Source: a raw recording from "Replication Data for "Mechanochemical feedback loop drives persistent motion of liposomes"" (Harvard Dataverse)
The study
A cell-free system with no living cells. Purified E. coli MinD, an ATPase that binds membranes with ATP, and MinE, which stimulates ATP hydrolysis and MinD release, are combined with cell-sized liposomes on a negatively charged supported lipid bilayer. Recordings vary buffer salts, lipid phase separation and the position of MinE's tag.

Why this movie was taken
In this run liposomes in sucrose were added onto an already formed Min pattern (25 mM Tris, 100 mM KCl), apparently shortly before frame 1 (inferred). Columns, left to right: mCherry-MinD (magenta), Atto488-MinE (green), Atto655-PE lipid, in bilayer and liposome (grey). Rows: top, view from above at bilayer level (mean of 2-3 planes); middle, view from above, maximum projection of planes from about 2 µm higher; bottom, x-z maximum projection, bilayer side down. Confocal stacks, 0.6 µm steps; 28 frames, 144 s apart, 0 to 64.6 min; 0.156 µm/pixel; a crop of a larger field. Limits: frame 1 is distorted by motion during the scan. From about frame 10 focus drift puts the bilayer below the stack, so the top row cuts above it and fading bilayer signal is not evidence of protein loss. Each panel has its own fixed contrast; the brightest objects clip.

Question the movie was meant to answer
After a liposome is added, how do its position and shape, and the MinD and MinE signals on it and the bilayer, behave over time?

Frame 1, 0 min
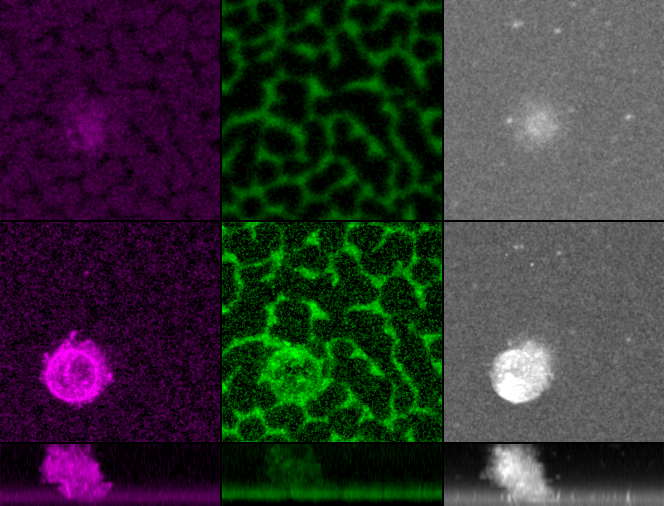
This is a protein-membrane reaction with no cells. MinD loads ATP, binds the negatively charged bilayer and recruits more MinD. It also recruits MinE, which triggers ATP hydrolysis and releases both proteins; MinD then reloads ATP in solution and rebinds. In other work, this cycle of cooperative binding and delayed release, coupled to diffusion, drives waves and standing patterns. Here, a liposome offers a second, mobile membrane, probably made dense by its sucrose so that it settles. The test is whether protein cycling on the two membranes can move or reshape it.

The bilayer is already patterned: MinE forms a branching network around MinE-poor domains, while MinD makes a more continuous carpet broken by narrow gaps. The gaps run along the MinE lines, so they probably mark where MinE is driving MinD off.

The liposome, roughly 9 µm across, has already recruited MinD, which coats its surface brightly, with MinE present more weakly. Separate contrast settings prevent reading this as a protein ratio. Its lipid and MinD signals reach down to the bilayer, so it is at or near contact. Its slanted side profile and ragged rim reflect movement during the scan, so it is probably not firmly attached, and its true shape cannot yet be judged.

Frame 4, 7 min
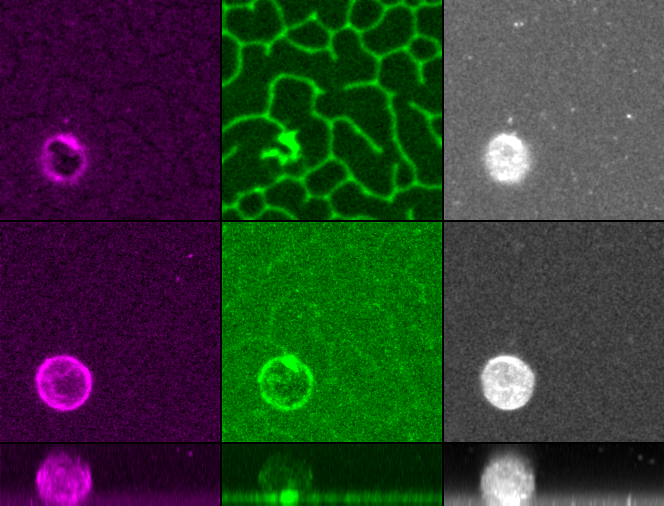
The liposome has settled on the bilayer and probably created a shared reaction zone where Min proteins cycle between two close membranes. Its outline is now smooth and round. Its base slides quickly at first, then only about 1.7 µm from 2 to 7 min, so contact seems to slow it without pinning it.

Under it, a MinE branch that merely curled into the footprint at 2 min has become a thick, off-centre patch by 5 min and persists. In side view the patch sits at bilayer height, with MinE also enriched on the adjacent liposome flank. The MinD signal within the footprint, brighter than the carpet throughout at 2 min, is by 7 min a ring around a spot darker than the carpet. Local MinD removal is possible, but the bilayer is already sinking in the stack, so the protein-free lumen may simply be entering the slice; MinD is also bright beside the patch. Perhaps the narrow gap traps released MinE so that it rebinds.

Elsewhere, MinE lines have thinned, some domains have opened into one another, and the network then holds nearly still. MinD and MinE haze above the bilayer both rise, perhaps from remixing after liposome addition.

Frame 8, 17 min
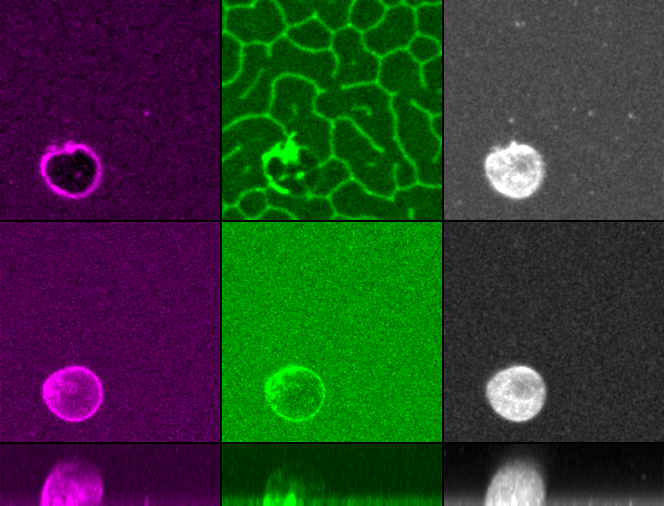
The liposome is now creeping persistently away from its MinE-rich side, so the lopsided reaction zone is probably coupled to its movement. It travels about 2.3 µm in roughly 10 min, in steps of 0.5 to 1 µm. Its heading swings by nearly 70° around 12 min yet still leads away from the MinE patch, which lags at the trailing edge and extends along that flank. By 17 min the patch sends ragged arms outward, and MinE elsewhere in the footprint encloses small MinE-poor holes.

The trailing side also deforms. The liposome, still round at 7 min, tapers toward the MinE-rich flank by 17 min, and lipid and MinD bulge from the rear edge near the patch. Perhaps local Min binding alters adhesion or bends membrane there, and the changed contact geometry in turn keeps MinE at the rear; simple drag on a sticky contact could also explain the taper. The wider MinD ring with its darker centre partly reflects slicing higher as focus drifts.

The surrounding MinE network barely moves, though short new MinE segments appear inside several domains.

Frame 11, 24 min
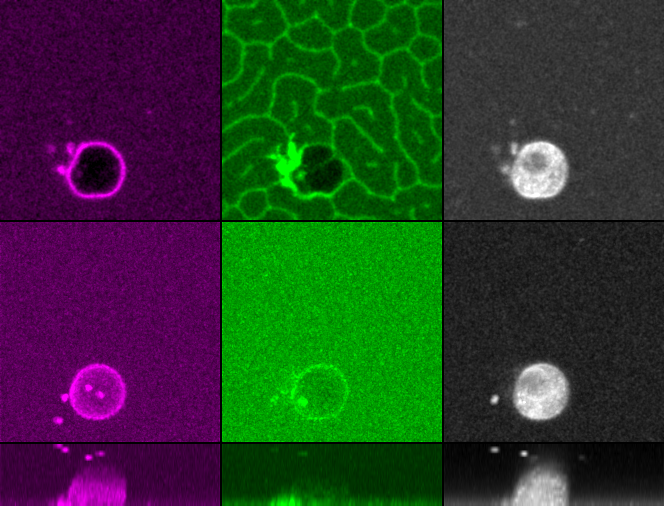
The liposome is now pulling free of its MinE-rich rear. It travels about 3.7 µm in 7 min, roughly twice its earlier pace, in steady steps away from the MinE patch. The patch follows only slightly, so by 24 min most of it lies behind the liposome on the bilayer, with longer ragged arms, while the MinE spots inside the footprint largely disappear. Beneath the front, a line of the bilayer MinE network stays where it was before the liposome came, so its passage does not erase the pattern it crosses.

The liposome's base stretches into a point toward the patch at 19 to 22 min, then rounds up, leaving small lipid-containing, MinD-coated bodies behind, one of them still touching the rear at 24 min. Membrane was probably tethered there and pulled off. This favours a sticky rear contact, but does not show whether Min turnover provides the driving force or merely modulates adhesion; slow flow remains possible, though the surrounding MinE network hardly shifts. MinE probably persists on the patch because the deposited membrane keeps offering binding sites.

The MinD-bearing particles high above at 24 min appear suddenly and are probably drifting vesicles, not shed material.

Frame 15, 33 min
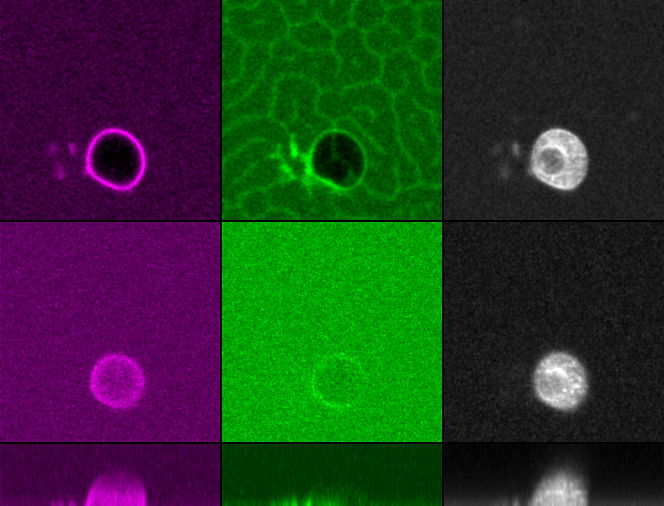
The liposome keeps moving away from its deposited membrane, about 3.6 µm in 9.6 min. Its steps shorten from 1.3 to about 0.8 µm, slower than in the last interval. The lipid- and MinD-bearing remnants stay almost in place, so they are probably anchored to the bilayer. Flow could still push the much larger liposome.

Beneath the liposome, a forked MinE line shows faintly through the dark footprint and matches the network that lay there before it came. The contact away from the rear therefore leaves the bilayer pattern largely unchanged; building a thick MinE patch seems special to the sticky rear.

The liposome's lower part flattens along the rear and points toward the remnants by 31 to 33 min, while higher sections stay round. A MinE-rich strip follows this edge, so a rear contact has probably persisted or re-formed. The abandoned patch breaks into separate arms, though focus drift exaggerates its fading along with the network's.

Inside, a lipid-bounded compartment becomes clear, but MinD and MinE mark mainly the outer surface; internal membranes are probably inaccessible to them. The dark MinD centre therefore largely reflects a protein-excluding lumen.

A protein-bearing particle seen against the upper flank at 26 min is gone by 29, consistent with a drifting vesicle.

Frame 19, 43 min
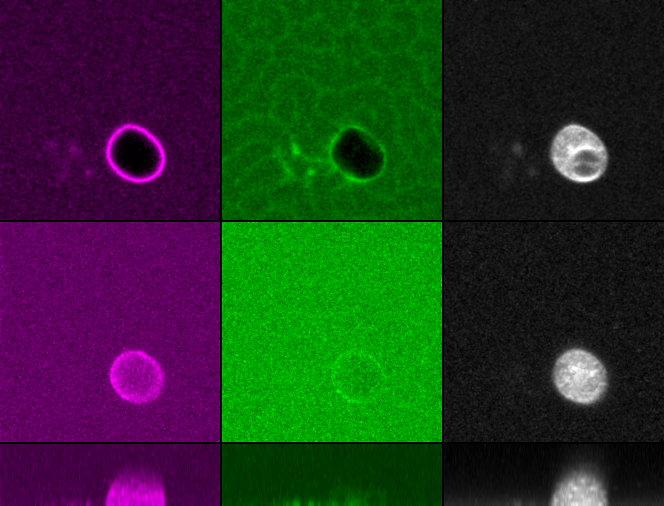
The liposome repeats its earlier release: it sheds another piece of rear membrane and moves on about 3.1 µm in nearly the same direction. Its rear corner, still joined to the MinE-rich strip at 33 min, leaves a small lipid- and MinD-bearing body on the spot by 36 to 38 min. This strengthens the case for a sticky, tethering rear contact. Steps then shorten from about 1 to 0.6 µm by 43 min, so losing this attachment does not bring a clear acceleration.

A thin MinE strand still reaches from the abandoned patch to the rear, possibly along a membrane tether, though no continuous lipid thread is resolved. The lower section stays oval, flattened along the rear flank, while higher sections remain somewhat rounder.

The internal compartment shifts from the rear toward the front of the lumen. It is probably mobile inside, and a low-lying body moving forward would argue against simple rolling, but its height is uncertain. The fading MinE network mainly reflects focus drift.

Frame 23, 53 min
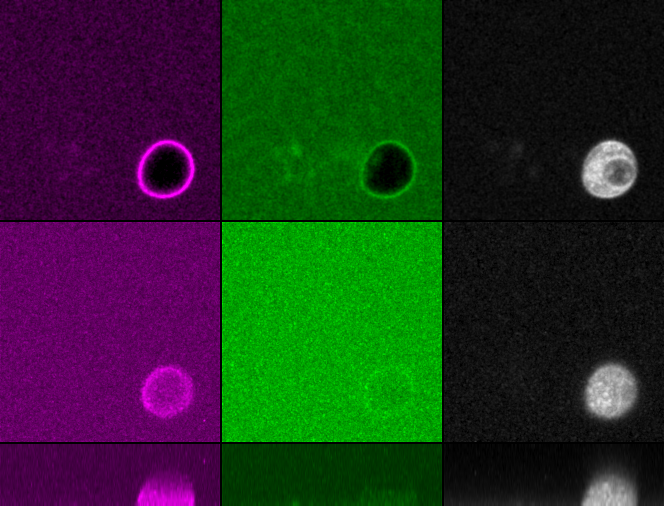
The liposome speeds up again, so its slowing at 43 min was only a brief lull. It travels about 5.3 µm in 9.6 min, in steps of about 1.1 to 1.6 µm, still leading away from the deposited membrane, though its path bends by about 50° at the start and swings back by the end. Motion this steady after nearly an hour argues against random diffusion, but slow flow remains possible.

Its lower section keeps reshaping: it is most oval at 45 min, flattens along its rear flank at 48 min, is nearly round by 50, and by 53 is oval again with its long axis turned by roughly a right angle. The contact on which the rear catches has probably shifted or let go. MinE lies along the rear flank through 50 min, then appears as a faint haze behind it. No new lipid body is resolved, though focus drift could hide one; the older remnants stay put.

The internal compartment lies to one side of the lumen at 50 min and shifts toward the leading side by 53 min. This wandering makes it a poor test of rolling, weakening my earlier argument.

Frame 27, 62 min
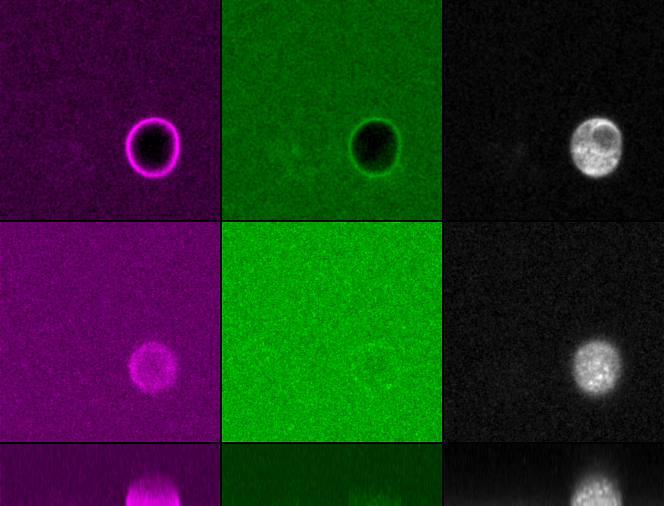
The liposome stops retreating and turns, so its direction is no longer set by moving away from the membrane it left behind. It nearly pauses from 53 to 55 min, then takes larger steps of about 1.1 to 1.6 µm, mostly sideways and partly back. Its net shift is just over 4 µm, ending about 2 µm closer to the MinE-bearing remnants, which stay put, so stage drift cannot explain the turn.

The turn weakens the case for constant one-way flow and for lasting repulsion from the old patch; changing flow or slow wandering remains possible. More likely, the contact was remodelled: the rear flank, still flattened at 55 min, rounds by 57, and the lower section is elongated roughly along the new path by 62. Perhaps a rear attachment let go, but the contact now lies below the stack.

The internal compartment swings from the old leading side toward the new one, by rotation or by sliding within the lumen. MinD still coats the outer surface all round, with weaker MinE, showing no clear new polarity.

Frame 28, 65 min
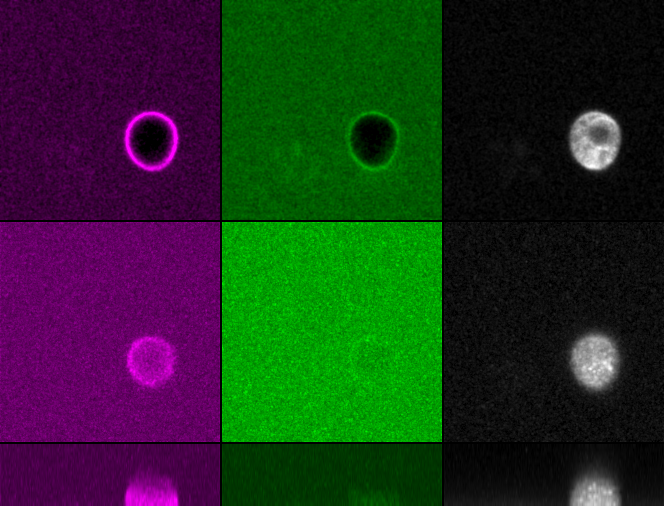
The liposome keeps to its new course, so the turn at 57 to 62 min was a lasting change of direction and not a brief wobble. In this step its lower section moves roughly 1 µm and the section above about as far the same way, so the whole body translates. Its distance from the faint MinE-bearing remnants, which stay put, hardly changes, so it is now neither retreating from nor returning to them.

The lower outline narrows slightly toward the new trailing end while the section above stays rounder. That resembles the earlier rear tapers, perhaps from a sticky contact dragging behind, but the change is small and the contact itself lies below the stack. The internal compartment slips from the leading edge toward the centre, consistent with a loose inclusion.

MinD still coats the whole outer membrane, with weaker MinE, so binding outlasts the hour of movement. The movie shows persistent, redirectable motion, but without a run lacking ATP or MinE it cannot establish that Min turnover powers it.

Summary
MinD binds both membranes using ATP, and MinE binds MinD and triggers its release, so the liposome and bilayer probably exchange proteins through the thin gap between them. At 0 min the bilayer already carries a MinE network within a MinD carpet, and the arriving liposome, about 9 µm across, is MinD-coated. By 7 min it has settled, with a thick, off-centre MinE patch beneath it. By 17 min it creeps away from that patch and its MinE-rich flank tapers. From 19 to 26 min the rear stretches and lets go, leaving MinD- and lipid-bearing pieces on the bilayer. A second piece is shed at 36 to 38 min. Motion slows near 43 min, resumes to 53 min, then turns and stays on the new course to 65 min. From 17 to 53 min the liposome shifts about 15 µm, while the network, as long as it is visible, and the remnants hardly move. MinD coats the outer surface throughout.

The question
Partly answered. The liposome moves persistently, mostly at 0.3 to 0.7 µm per min, reshapes mainly at its lower rear, and changes direction late (17, 24, 33, 53 and 65 min). MinD stays around its outer surface. MinE is first concentrated at the trailing contact and on the shed membrane (17 to 33 min); its excess along the rear weakens but lasts to about 50 min, and it is then weak and nearly even around the liposome by 53 to 65 min. The bilayer network thins early, then holds nearly still, even beneath the passing liposome (24 to 38 min), until focus drift hides it. Because the contact lies below the stack later, its MinE state during the turn is unknown. Without runs lacking ATP or MinE, the movie does not show that Min turnover drives motion; flow and adhesion remain possible contributors.

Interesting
1. The liposome sheds rear membrane where MinE is enriched (19 to 26 and 36 to 38 min). Another liposome in this dataset (Fig-1) also leaves lipid behind, as thin threads lined by MinE. Min proteins may strengthen adhesion or bend membrane there, or a pre-existing sticky spot may gather MinE. In other work, Min oscillations with membrane adhesion spread flat vesicles over a bilayer (PMC7986748). Shedding is fairly certain, its cause is not. Test: repeat without MinE or with a non-binding MinD, imaging the contact by TIRF.

2. MinE stays on the abandoned patch after the liposome leaves (24 to 33 min), so a close overlying liposome is not needed to hold it. Nor is one enough to build a patch, since the liposome crosses other parts of the network without visibly changing them. Deposited lipid probably offers extra binding sites. Moderately sure, as drift hides its true decay. Test: FRAP on the patch with locked focus, to separate turnover from trapped protein.

3. An internal compartment wanders through the lumen while MinD and MinE mark only the outer membrane (33 to 65 min). The liposome is probably sealed to protein despite losing membrane. Fairly sure of exclusion, less of sealing. Test: add a soluble dye outside and watch for entry during shedding.

